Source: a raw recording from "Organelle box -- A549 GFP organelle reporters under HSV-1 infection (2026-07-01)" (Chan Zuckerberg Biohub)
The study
Live human A549 lung adenocarcinoma cells, each well carrying one GFP-tagged organelle marker, are filmed uninfected or infected with mCherry-tagged herpes simplex virus 1 at MOI 3. The collection is meant to record organelles and cell state over time; for this marker there are 9 control fields (one well) and 16 infected fields (another well). Fields of one well may overlap and are not independent replicates.

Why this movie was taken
It is one control field; no virus was added. Top left, GFP-NPM1 (nucleolus marker), a maximum projection that may not span the cells' whole depth. Top right, label-free phase reconstructed from brightfield, one plane. Bottom left, the virus's mCherry channel, one plane. Bottom right, Hoechst (DNA), one plane. Spinning-disk confocal, 0.351 µm per pixel. Seven frames, every 3 h from 0 to 18 h after virus was added to the infected wells; cells can move, divide or detach unseen between frames. Fluorescence is reduced in size, with fixed contrast and gamma 0.7; the brightest parts can saturate. Bleaching, drift and focus are not corrected.

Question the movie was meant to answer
Without virus, what do the NPM1 signal, nuclei and cells look like over 18 h, and does anything change?

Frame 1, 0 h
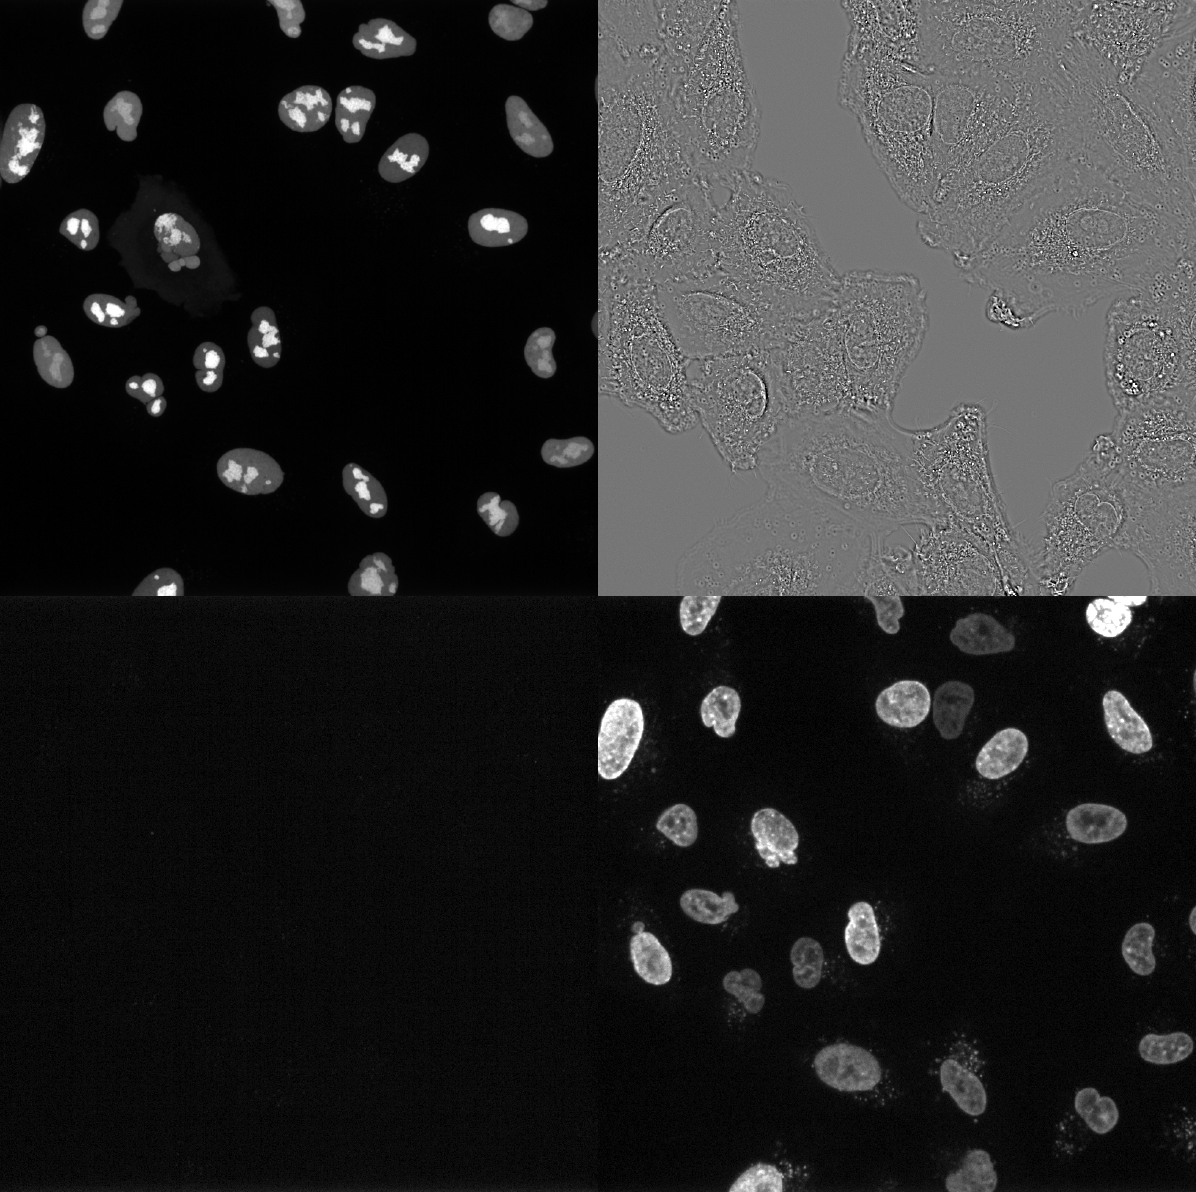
These are A549 lung carcinoma cells, and GFP-NPM1 reports on their nucleoli, where ribosomal RNA is made and ribosomal subunits are assembled. NPM1 concentrates in the outer granular component, a liquid-like layer it helps form by binding RNA and basic proteins. It also exchanges with the nucleoplasm and shuttles to the cytoplasm. In other work, blocking rRNA synthesis rounds nucleoli and releases NPM1, while mitosis disperses it. HSV-1 also remodels nucleoli, so this uninfected field sets the baseline for shape, partition and cell turnover.

At 0 h the culture looks healthy and subconfluent, with flat, spread cells bordering open substrate and no clear mitotic figure. Most nuclei hold one to several irregular, lobed nucleoli above a dimmer nucleoplasmic pool, as expected if ribosome production is active. Brightness differs widely between cells, probably through unequal tagged-protein expression. The mCherry channel is dark, consistent with no virus.

Several nuclei are lobed or budded, plausibly from the faulty divisions of an aneuploid line. The most extreme carries a cluster of DNA-containing lobes, and its cell alone has obvious GFP throughout the cytoplasm. Nuclear-envelope rupture could leak NPM1 this way; recent mitotic exit or altered transport could too, and one frame cannot decide.

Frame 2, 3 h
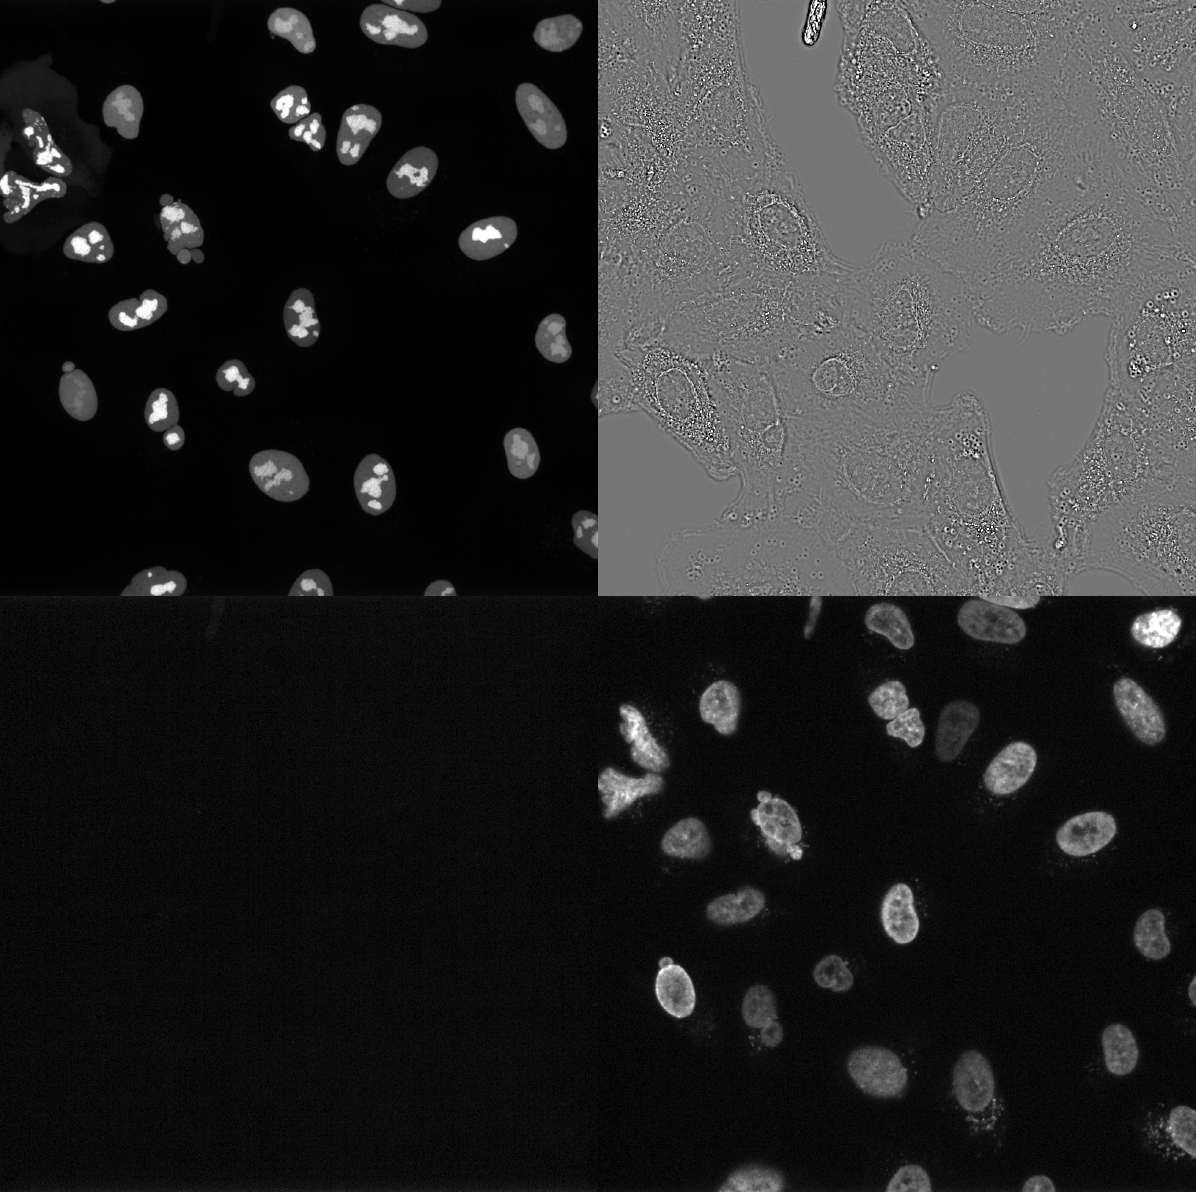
The culture is still cycling and migrating. At the field edge, a pair of angular nuclei with elongated, branching NPM1 sits amid cytoplasmic GFP, near where a single large nucleus lay at 0 h. This pair is probably freshly divided, its nucleoli reassembling while re-import finishes: nucleoplasmic NPM1 already stands roughly five-fold or more above the cytoplasm, so both envelopes hold. Elsewhere a round nucleus has been replaced by two smaller touching nuclei with compact nucleoli and little cytoplasmic GFP, plausibly a division further into G1. Mitosis itself fell between frames, and separate cell borders are not clear.

The clustered-lobe cell has lost its cytoplasmic GFP but kept its buds, so the earlier release was transient. Unlike the new pair it had no sister nucleus in the same cytoplasmic NPM1, so a repaired envelope rupture fits at least as well as recent mitotic exit. In other work, blebbed nuclei rupture repeatedly and reseal within about 10 minutes (PMC13761373).

One nucleus with a micronucleus, already low in nucleolar contrast at 0 h, now shows almost uniform NPM1 and a sharper Hoechst rim. It could be entering prophase or stressed. Most other nucleoli remain irregular, and spreading cells have bridged part of the open gap.

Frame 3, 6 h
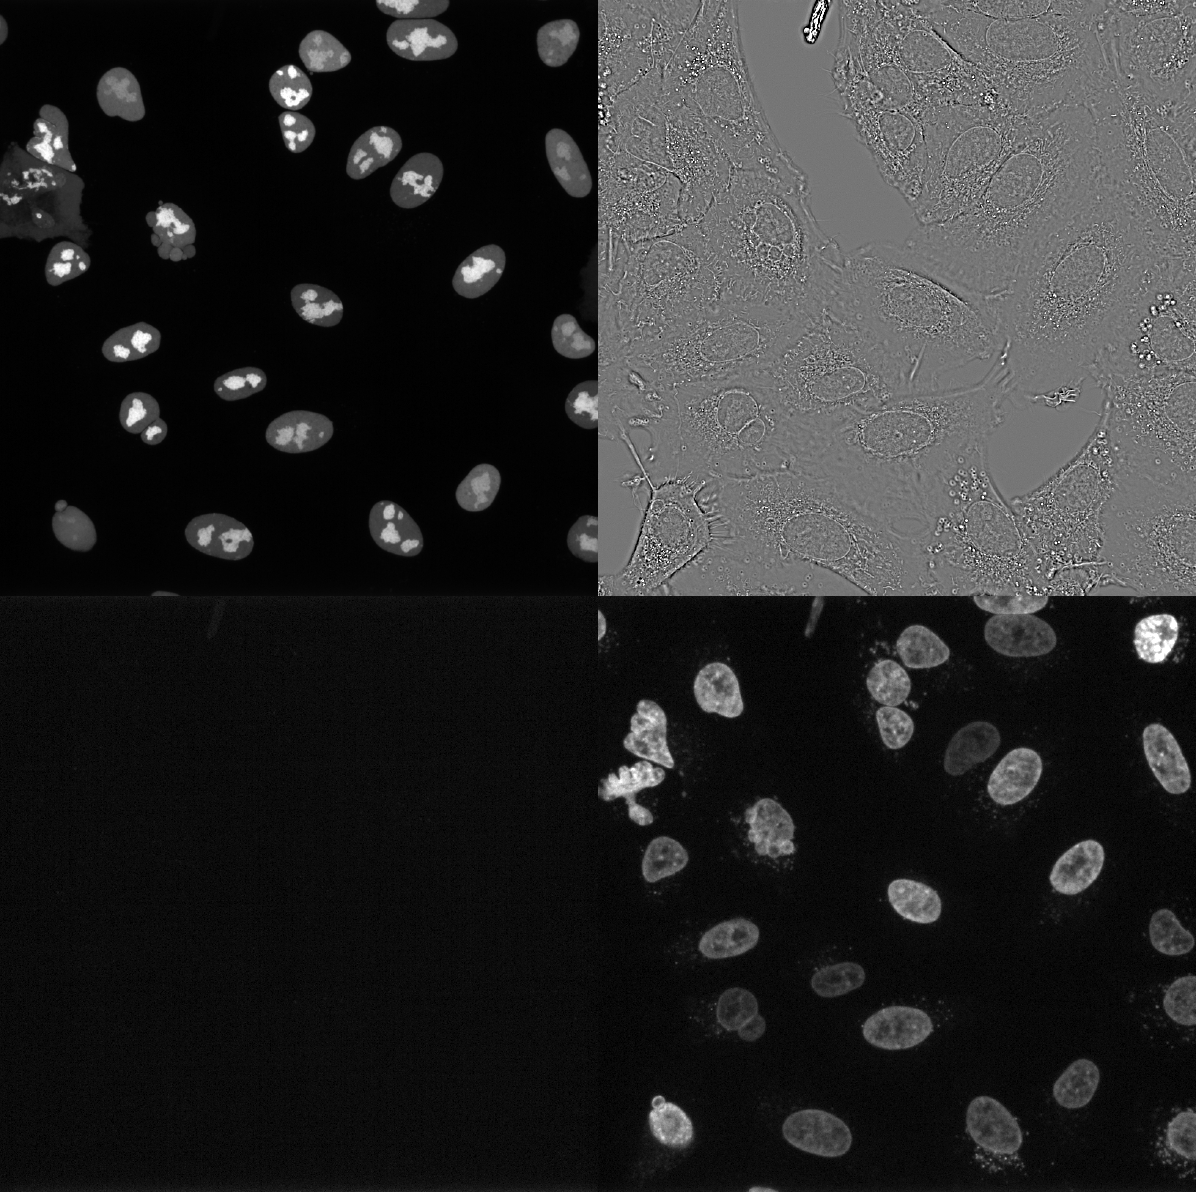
The presumed sister cells at the field edge have diverged, although both nuclei are lobed in Hoechst. One has cleared NPM1 from its cytoplasm and gathered it into discrete nucleoli, as a G1 nucleus with working import would. The other, with a tail-like lobe, has gone backwards: at 3 h its nucleoplasm held several times more NPM1 than its cytoplasm, but now the two are about equal around fragmented nucleoli, and its cytoplasm is two to three times brighter. A nucleus that was already retaining NPM1 and then lost it has probably ruptured its envelope since 3 h, perhaps at a weak site left by a faulty division, rather than being slow to import.

The micronucleated cell keeps its diffuse NPM1 inside the nucleus, so the envelope still holds, but nuclear NPM1 has fallen by about 40% since 0 h. Its chromatin is granular, and the cell has pulled in, leaving retraction fibres, after moving some 45 µm. Such a long state makes ordinary prophase at 3 h less likely. Nucleolar stress or early death fits better, though mitotic entry now remains possible.

Elsewhere nucleoli stay irregular, the other paired nuclei have rounded, and cells have spread further into the open gap. The mCherry channel remains dark.

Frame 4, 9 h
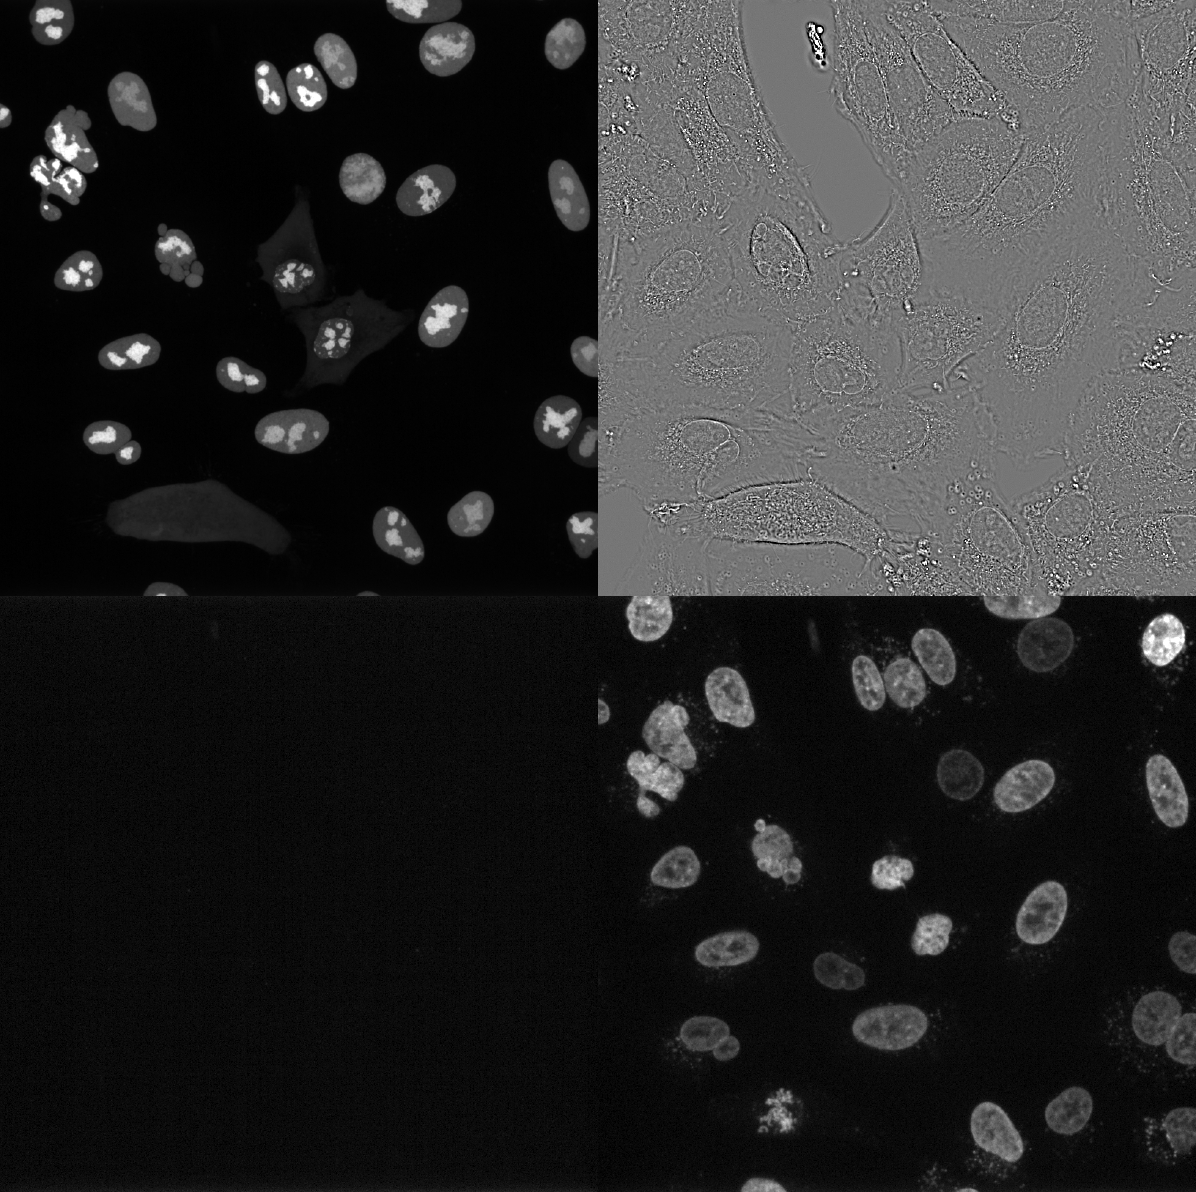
The cycle continues without virus: one cell has divided since 6 h and another is in mitosis. Where a single nucleus lay mid-field, two small, compact nuclei now face each other. Both carry several nucleolar fragments, many fine NPM1 granules toward the nuclear rim, and cytoplasmic GFP: the likely early G1 state in which nucleoli reassemble before NPM1 re-import is complete.

Lower in the field, an elongated cell has lost its nuclear boundary; NPM1 fills it evenly and Hoechst shows scattered, condensed chromosomes. This fits prometaphase, though the chromosomes are not aligned and the cell is poorly rounded, so defective mitosis is possible. The likelier mother is the large neighbour that had discrete nucleoli at 6 h: it lay only about 10 µm away. The former micronucleated nucleus lay over 40 µm away and held clearly less NPM1 than this cell does. That cell can no longer be found; it was heading for the field edge and may have left or detached, so its diffuse NPM1 cannot be tied to mitosis.

The leaky sister has regained nuclear NPM1 despite its lobes, so that defect was reversible, probably resealed. Another nucleus has rounded and its NPM1 has become blotchy and nearly uniform: prophase or nucleolar stress.

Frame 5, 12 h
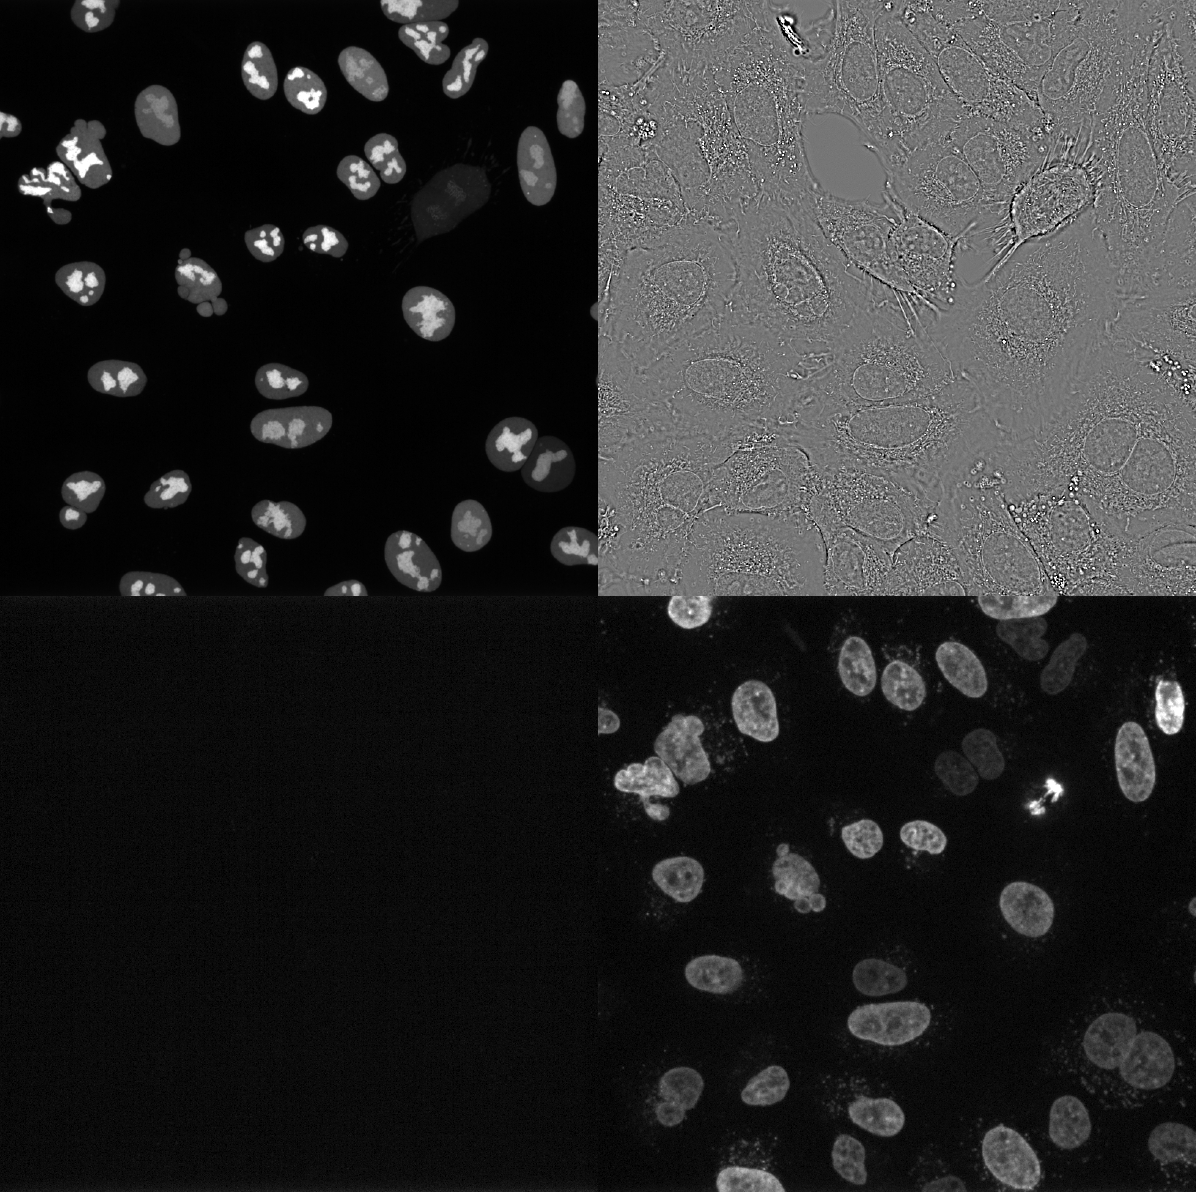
The culture passed through a burst of divisions, showing nucleoli breaking down and rebuilding without virus. The nucleus with blotchy, nearly uniform NPM1 at 9 h has given way to two adjacent daughters with discrete nucleoli, which favours mitotic entry over the stress I left open. A dimly Hoechst-stained nucleus near the field edge was likewise replaced by two equally dim ones, probably another division.

Beside the first pair, a cell has pulled in on retraction fibres and holds two condensed chromosome masses, probably in anaphase. Its NPM1 is spread through the cell but faintly enriched on both masses, as expected if NPM1 joins the chromosome coat.

The early G1 pair from 9 h has cleared its cytoplasm and holds fewer, larger nucleoli, consistent with re-import and fusion of fragments.

The disordered prometaphase cell is gone, and three unaccounted-for nuclei lie nearby: a three-way division, or two daughters plus a migrant.

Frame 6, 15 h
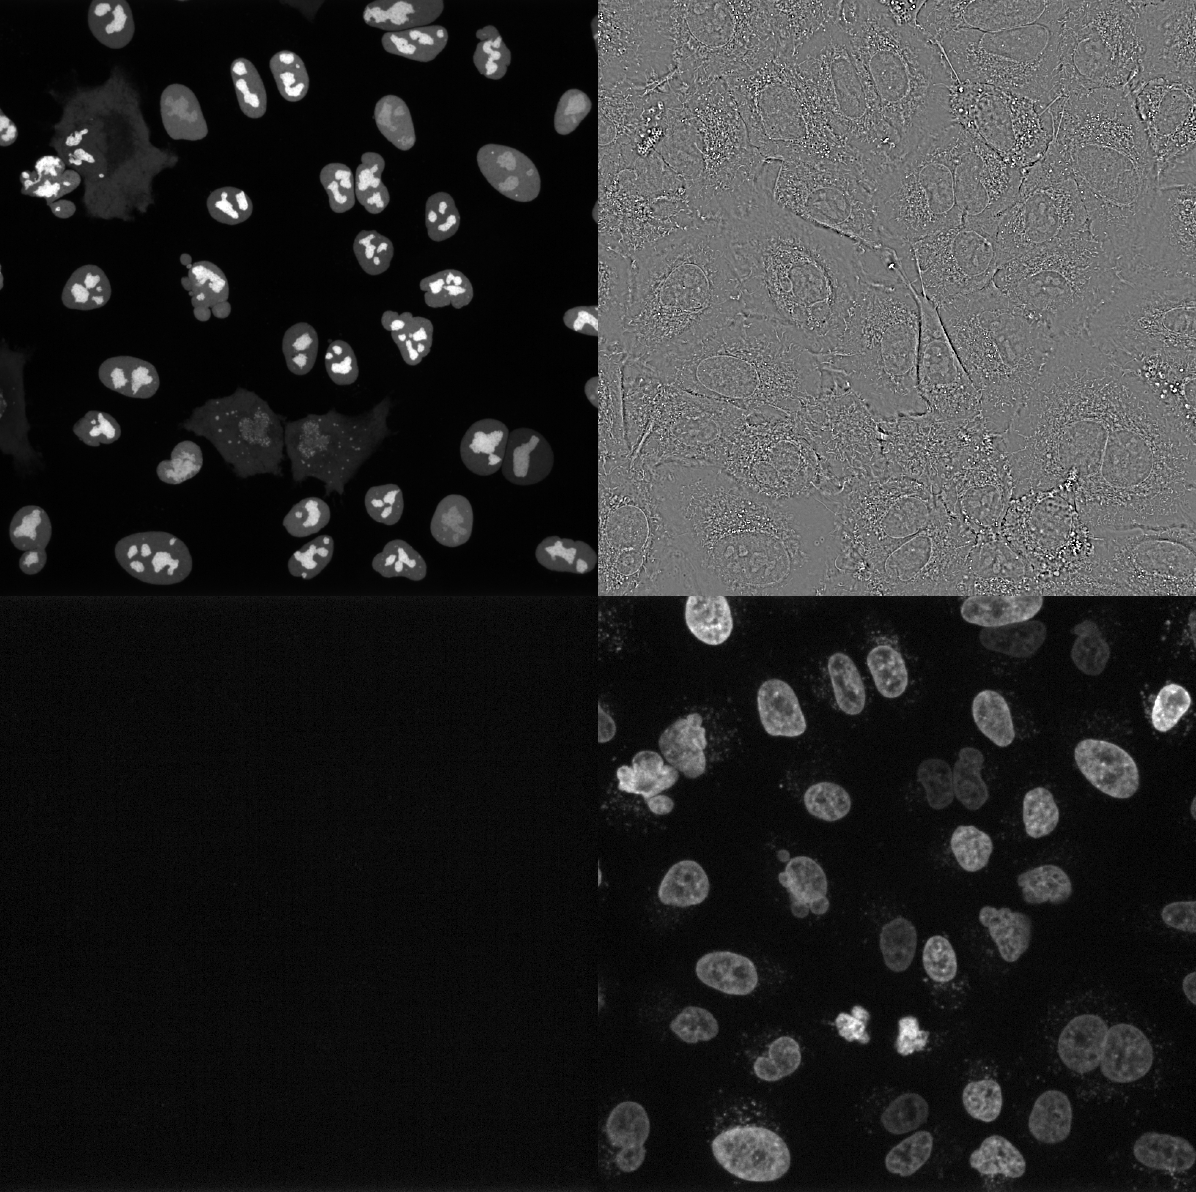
The division burst continues, catching a stage not seen before. Mid-field, two spread daughters carry ragged, condensed chromatin with granular NPM1 on it, while other NPM1 sits in cytoplasmic dots. This fits late telophase: in other work, such dots are nucleolus-derived foci, which contain NPM1 and pre-rRNA and appear as nucleoli begin to rebuild (PMC3347620). The elongated nucleus formerly there is the likely mother.

The anaphase cell has probably yielded two daughters with discrete nucleoli and cleared cytoplasm, so reassembly and re-import took under 3 h. Two larger nuclei were likewise replaced by smaller pairs, one lobed, again suggesting imperfect segregation.

Of the lobed sisters near the field edge, the one that had held its NPM1 at 6 h has now flooded its cytoplasm: its nucleoplasm is barely brighter than the cytoplasm, although its chromatin stays uncondensed and its nucleoli persist. Its tailed sister, leaky at 6 h, now keeps NPM1 inside. That argues for interphase envelope rupture rather than mitosis, and suggests that both products of this division have fragile envelopes. Nucleolar NPM1 is probably held back by binding.

Cells have closed the remaining gap; mCherry stays dark.

